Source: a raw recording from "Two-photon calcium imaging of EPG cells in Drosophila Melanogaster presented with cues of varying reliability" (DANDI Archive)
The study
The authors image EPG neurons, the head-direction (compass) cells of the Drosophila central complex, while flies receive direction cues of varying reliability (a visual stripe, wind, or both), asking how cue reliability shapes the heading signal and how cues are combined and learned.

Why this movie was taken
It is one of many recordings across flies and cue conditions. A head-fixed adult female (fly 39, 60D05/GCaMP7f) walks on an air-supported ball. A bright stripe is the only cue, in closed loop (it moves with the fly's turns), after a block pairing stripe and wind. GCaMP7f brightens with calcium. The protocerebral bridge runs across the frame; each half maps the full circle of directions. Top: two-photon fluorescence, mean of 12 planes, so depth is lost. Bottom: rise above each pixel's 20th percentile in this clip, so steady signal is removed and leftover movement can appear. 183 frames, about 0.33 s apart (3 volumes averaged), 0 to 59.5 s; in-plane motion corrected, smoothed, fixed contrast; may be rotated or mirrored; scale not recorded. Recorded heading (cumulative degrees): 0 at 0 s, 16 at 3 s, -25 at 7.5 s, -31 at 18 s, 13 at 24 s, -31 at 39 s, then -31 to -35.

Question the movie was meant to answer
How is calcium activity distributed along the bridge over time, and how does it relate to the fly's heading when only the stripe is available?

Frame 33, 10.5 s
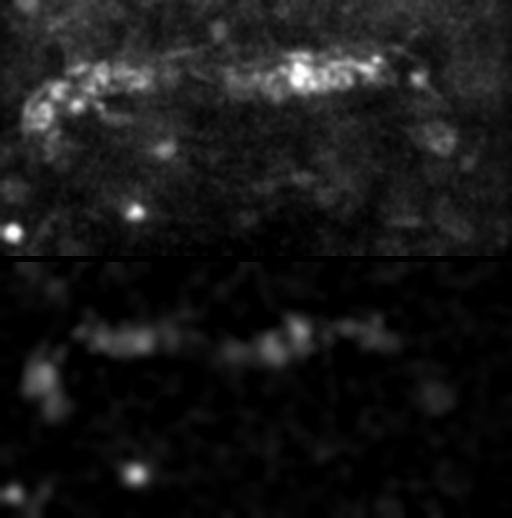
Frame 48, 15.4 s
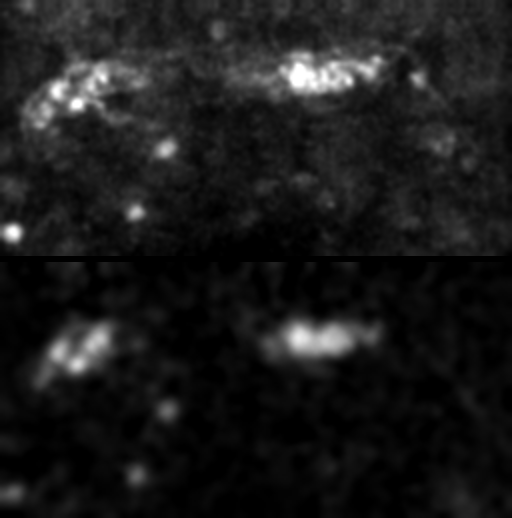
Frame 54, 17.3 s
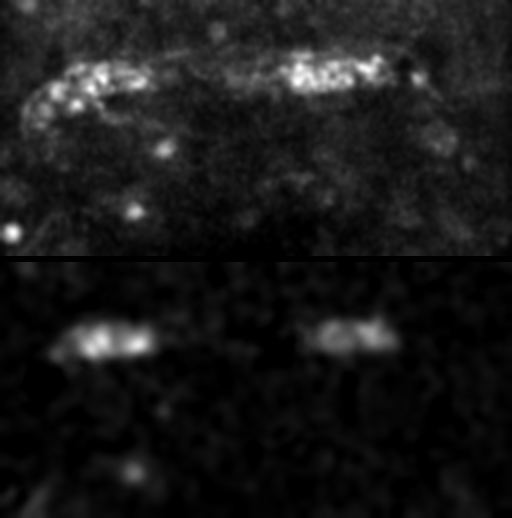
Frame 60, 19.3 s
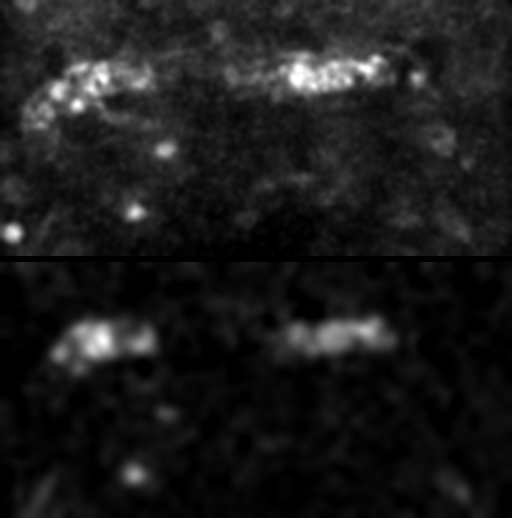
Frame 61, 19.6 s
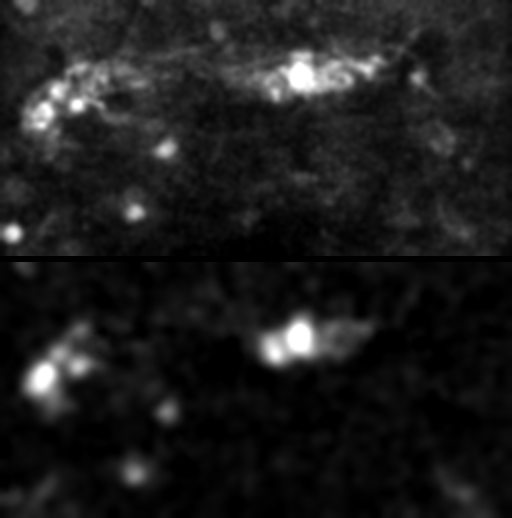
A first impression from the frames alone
A faint second activity pattern appears at the same alternative place in two quiet periods. Seen: at 10.1 to 10.5 s, with heading fixed near -21 degrees, calcium rises at the outer tip, the opposite medial terminals and weakly the far outer end, while the main pair stays active with a low-activity gap between. By 11.8 s the original pair alone remains. In the last frame (59.5 s), with the main bump again on the medial/outer pair, very faint signal lies at the same three sites. These sites form the pattern the bump held at positive headings. Inference: weak drive may let a second bump compete, perhaps a second cue-to-bump offset kept from the stripe and wind training, or the opposite lobe of a flattening ring profile. The 59.5 s instance is near noise.

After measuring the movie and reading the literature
Fly compass signal briefly flattens while heading holds
Once in this clip, for about two seconds with no change in the sampled heading, a fly's compass activity spread from one peak into a nearly flat pattern, with a brief lean toward a place it had held earlier, and then returned; a claimed repeat at the end is too faint to count.

Tests that could not be run come first: forward walking speed, finer heading, single planes and the earlier training block are not supplied, so neither weak drive nor a training memory can be tested. The test for a second lobe in both halves came out negative here, 0 of 183 frames.

Fly compass cells usually hold one peak on a ring, seen once in each half of the bridge. The first reader reported a second pattern in two quiet periods. One of the two is real. At 9.5-11.1 s the left tip and right medial sites brightened, peaking at frames 33-34, while the main sites dimmed and recovered. The left tip rose by 6-8 noise units, with residual in-plane shift at most 0.1 pixel. The third claimed site, the far outer end, was already decaying. The claimed repeat at frame 183 lies at the top of late fluctuations and carries 0.03-0.06 of the alternative pattern.

Is it a flattening or a second bump? The evidence is split. The directional component fell from 0.30-0.51 to 0.07-0.17 while overall activity stayed at 0.37-0.46. At frames 30-31 the main pattern plus a uniform rise fits better than adding the earlier pattern. At frames 33-34 the opposite holds with one template (64 v 91 without the bright spot) and not with another (91 v 91). The left half has a genuine dip; the right is almost flat. I therefore favour a flattening with a brief lean toward the earlier place, about 50%, over competing bumps, about 30%.

Processing could have contributed. Averaging three volumes and sensor decay could merge a fast hop into a mixture. Averaging 12 planes hides depth changes. Baseline and scale are taken from this one-minute excerpt and change the depth of the dip, and a partly saturated spot hides detail in the right half. Baseline choice did not change the frames 33-34 preference.

Across six movies, this is the only run of consecutive flat-but-active frames with constant sampled heading, one run in 521 still frames; similar frames also occur around turns. Fly 33 shows two clear lobes, but in turning intervals, so it is not a repeat of this event.

The source paper fits one bump, discards poor fits, and excludes immobility from its accuracy measure. This moment would probably be discarded, an inference from my own fit. It is the nearest paper I opened. Jumps after stimulation are described in PMC9286743 and uniform activity under weak model coupling in PMC5440168. What remains new is one short event in one fly; its cause is untested.

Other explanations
1. Partial second bump or brief competition at the earlier place (about 30%). For: frames 33-34 as above, left-half gap, opposite changes at tip and main sites. Against: no frame in this movie has a second lobe above 0.15 in both halves (0 of 183; left 0.17-0.21, right 0.07-0.10 at frames 33-34), while the same test finds 12 frames in fly 33; frames 30-31 favour a uniform rise.
2. One bump hopping quickly, or turning and returning between heading samples, blurred by sensor decay and 3-volume averaging (about 17%). It would give the same mixture and cannot be excluded. Against: frame 33 (10.46 s) nearly coincides with a heading sample of -21; the left middle does not brighten as in a travelling bump (frames 50, 61, 120). A jump across the ring would escape that.
3. Movement or focus (about 3%). Against: shift at most 0.1 px and opposite signs within each half. Axial motion is not testable in a 12-plane mean.
4. A second cue-to-bump offset kept from training: not testable here. No preceding block of this fly, and absolute heading is not linked between files. Both positions occur within this one block, so training memory is not needed.

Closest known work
Nearest: PMC12321575 (opened), the source. Same: bump shape varies and poorly fitted time points are recognised and discarded. Differs: no description found of one flattening with a lean to an earlier place. That single description is all that is left as new.
PMC9286743 (opened, passages): says Kim et al. 2017 made the bump jump by local optogenetic stimulation, with smooth moves changing to jumps near 90 degrees. Differs: imposed, and the bump stays.
PMC5440168 (opened, passages): model activity becomes relatively uniform when P-EN to E-PG coupling is near zero. Differs: model of reduced coupling.
PMC12724720 (opened by keyword): nothing on two bumps found.
PMC9584540 (abstract only, not opened): multiple bumps in attractor theory.
PMC4704792: tried, not in the open collection.

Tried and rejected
- One- versus two-von-Mises fits, all sites: delta AIC 1.3, 2.7, 1.7 at frames 33, 34, 35, but -0.8 on their average; without the bright-spot bin -2.4, -0.5, 1.7 and -2.1. Not a clean test: it also favours two components for plain single bumps (frames 10-11, 114).
- Second harmonic over first: by 0.01-0.03 at frames 33-34, only 2 frames.
- Both-half second lobe: 0 of 183 here.
- Template mixtures: split result, favouring flattening at 30-31 and a partial alternative pattern at 33-34 with one of two templates.
- Quiet as a requirement: flat-but-active frames occur in still (16, 30-35) and turning intervals (66, 97).
- Saturation: 48 saturated pixels in the spot at frame 33.

